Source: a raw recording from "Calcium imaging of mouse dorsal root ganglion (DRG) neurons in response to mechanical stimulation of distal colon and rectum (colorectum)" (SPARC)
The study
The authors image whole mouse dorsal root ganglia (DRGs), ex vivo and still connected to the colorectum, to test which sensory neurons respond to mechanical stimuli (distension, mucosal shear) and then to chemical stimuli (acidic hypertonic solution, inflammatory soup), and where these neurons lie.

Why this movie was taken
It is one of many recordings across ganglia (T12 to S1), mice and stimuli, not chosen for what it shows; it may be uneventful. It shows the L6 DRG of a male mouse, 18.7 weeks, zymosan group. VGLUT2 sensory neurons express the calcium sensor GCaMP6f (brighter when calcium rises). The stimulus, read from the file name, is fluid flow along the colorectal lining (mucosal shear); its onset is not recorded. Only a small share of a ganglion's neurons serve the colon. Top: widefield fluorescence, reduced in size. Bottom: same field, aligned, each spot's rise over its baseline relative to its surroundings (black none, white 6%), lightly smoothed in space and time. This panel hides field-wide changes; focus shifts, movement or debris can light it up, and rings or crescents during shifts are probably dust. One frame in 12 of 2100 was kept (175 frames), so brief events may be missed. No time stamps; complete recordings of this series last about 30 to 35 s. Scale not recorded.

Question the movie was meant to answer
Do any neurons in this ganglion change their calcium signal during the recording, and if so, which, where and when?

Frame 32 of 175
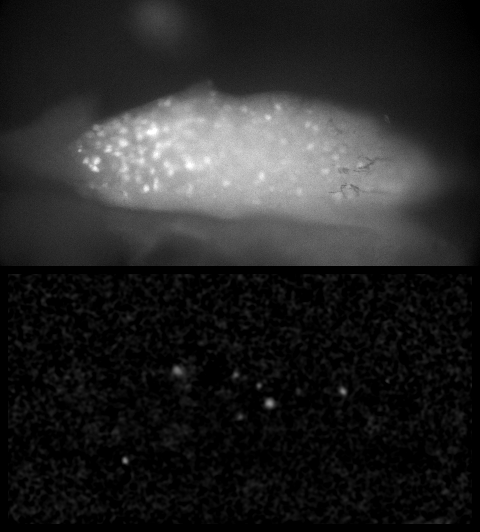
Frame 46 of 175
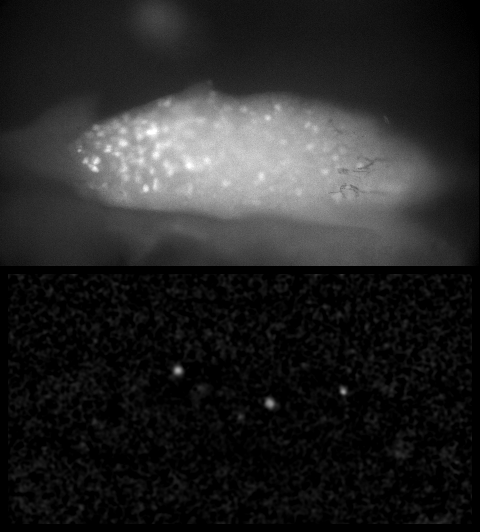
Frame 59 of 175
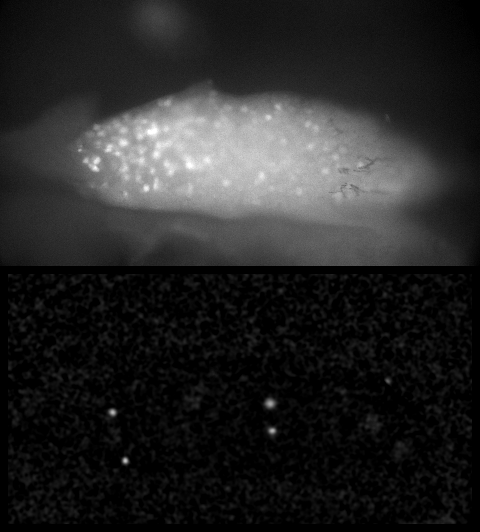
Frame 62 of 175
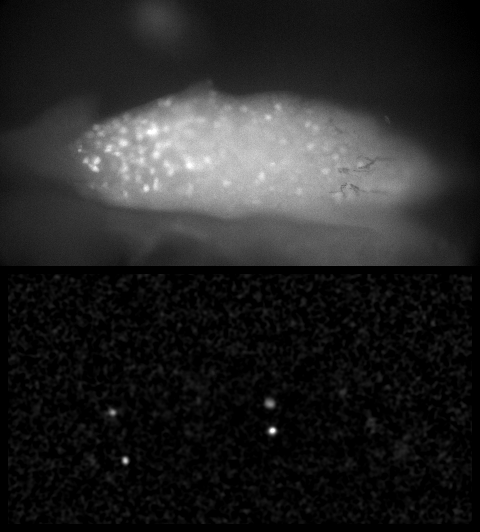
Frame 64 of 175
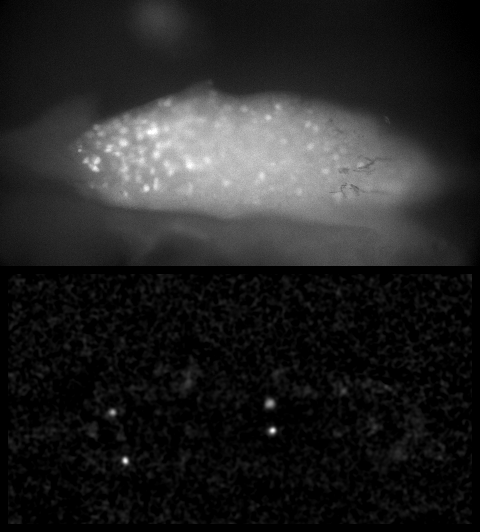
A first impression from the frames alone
Very flat calcium plateau of about 100 kept frames that ends within about a second. Frames: this soma rises around frame 30, stays at a moderate, nearly constant level until about frame 125, and is near background by frame 130 to 135. Other cells fluctuate, burst or fade meanwhile. Knowledge: a calcium level far outlasting the decay seen when other somata stop implies continued entry, usually spiking. Inference: a regular tonic discharge with little adaptation that switches off. A slowly adapting afferent, an ongoing pacemaker-like discharge in a zymosan-treated animal, or a non-spiking calcium plateau could all do this.

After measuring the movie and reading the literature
Gut-flow nerve cell stays active through most flow
One sensory nerve cell switched on as fluid probably began to flow through the mouse's bowel, stayed active with only modest fading, and switched off about two seconds before the flow seemed to end, much like a known type of slowly tiring gut sensor.

The observation holds for one soma, 1 of 14 active spots in this movie. It leaves baseline at frame 28-29, reaches 90% by frame 32, stays about 4.5% above its surroundings until frame 125-126, and is half down by about 130. It is in the raw upper panel, not only the processed one, and its timing barely changes with region size or background. It stands about 19 noise units above the tissue and is a filled disc, not an edge pattern. It is not perfectly flat: it sags by a fifth to a quarter and partly recovers.

Three things could not be tested: when flow began, what the pressure was, and whether the cell spiked. The tissue gives a probable flow marker. Jitter starts at frame 27 and settles after a step at 137-140. Similar epochs appear in 3 of 4 shear recordings; the fourth shows none, and 2 of 2 distension recordings show step-like shifts instead. Onsets cluster at jitter onset in both shear movies of this ganglion: 5 of 14 cells (1.2 expected) and 6 of 14 (1.6 expected), with the window chosen after looking. Recruitment by flow is therefore more likely than a pacemaker.

Several results go against a strict flow readout. The soma falls 8-12 frames before jitter ends. Offsets in this movie do not cluster there (2 of 14, chance). In the second shear movie the soma, separated from an overlapping neighbour by a fit, starts about 25 frames late, though it lasts to the end. Two T12 shear movies had no such cell, but few active ones.

The end needs no special mechanism. Its decay constant, 4.7 kept frames, is near two of four neighbours (5.0 and 6.2; the others 7.1 and 9.6) and fits the lab's 1-2 s recovery. A 97-frame plateau therefore requires continued calcium entry. Spiking is inferred from the lab's calibration, where transients sum above 0.5 Hz and fuse beyond about 4 Hz. Plateau ripple is not good evidence, because 3 of 135 static bright spots match it under the same jitter. One frame in 12 was kept, so single spikes are out of reach.

In both distension movies the same soma answers only in short, late bouts, which suggests a gut afferent. Three other spots plateau through flow in the second shear movie, of 14; one may be movement.

The source paper plots shear responses (Fig. 6 caption) without discussing adaptation in the parts read. The nearest opened paper, PMC6288476, already describes slowly adapting pelvic afferents and ones answering both stretch and mucosal distortion. What remains is a clear single example, with a modest contrast between sustained flow and brief distension responses. A zymosan effect cannot be judged.

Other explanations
1) Ongoing discharge unrelated to flow, about 12%. For: several cells are active before frame 27 (G, D); the offset is not flow-locked here; the onset is late in the second shear movie. Against: onset with the jitter, silence for 26 frames before and about 40 after, and no such plateau in 2 of 2 distension movies.
2) Drive by wall tone or pressure rather than mucosal shear: inside the best explanation, not separable without a pressure trace. For: responses to distension and the early offset.
3) Non-spiking calcium plateau, about 6%. It cannot be excluded: there is no electrical recording and the ripple is weak evidence (3 of 135 static spots match it). Against: this system's somatic signals track spikes (PMC6513768).
4) Motion, focus, illumination or processing artefact, about 2%. Against: z about 19, a filled disc, top-panel trace, stable to ROI and background choice.
5) One early burst with slow decay, under 2%. Against: tau about 5 frames, plateau about 97.
6) Blend of two somata, about 3% here. A small neighbour 2 px away does contaminate the second shear movie; here the footprint is one round disc centred on the larger cell.

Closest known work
Nearest: PMC6288476 (opened, passages), a review: pelvic muscular afferents adapt slowly to maintained distension, and pelvic muscular/mucosal afferents respond to mucosal distortion and low-threshold stretch. Same kind of cell; differs in stimulus (flow) and method. Left as new: one soma imaged holding its signal through most of a flow epoch while answering distension briefly.
PMC7991386 (opened): same lab, preparation and stimuli, with single-neuron shear traces. Differs: no flow-long response described in the parts read, and shear firing called mostly low-rate.
PMC6513768 (opened, parts): same lab; Fig. 3C caption, typical response to luminal shear; GCaMP6f recovers in 1-2 s, sums above 0.5 Hz, single spikes resolve to 4 Hz. This explains both plateau and prompt fall. Differs: no flow-long plateau described in the parts read.
PMC3791392 (abstract opening only): stretch-activated firing of mouse colon afferent endings.

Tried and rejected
Motion, focus, illumination and ROI-choice artefact: rejected.
Ripple as proof of spiking: dropped, since 3 of 135 static bright spots show as much.
Offset locked to the end of flow: not supported in this movie (2 of 14, chance level); weak in the second (7 of 14, fraction 0.046).
Single slow decay, and an unusually fast switch-off: both rejected.
Taking the second shear movie's peak as the same cell: rejected; a two-source fit was used.
Three further flow-long spots in the second shear movie (of 14): kept as a count only. The one at (162,378) lies near vessel or debris edges that also light up in the main movie's effect map, so it may be movement.
Lyr1 and Lyr2 as two planes of one trial: not supported, since timings differ.
Literature searches showed no closer case in titles or abstract openings.

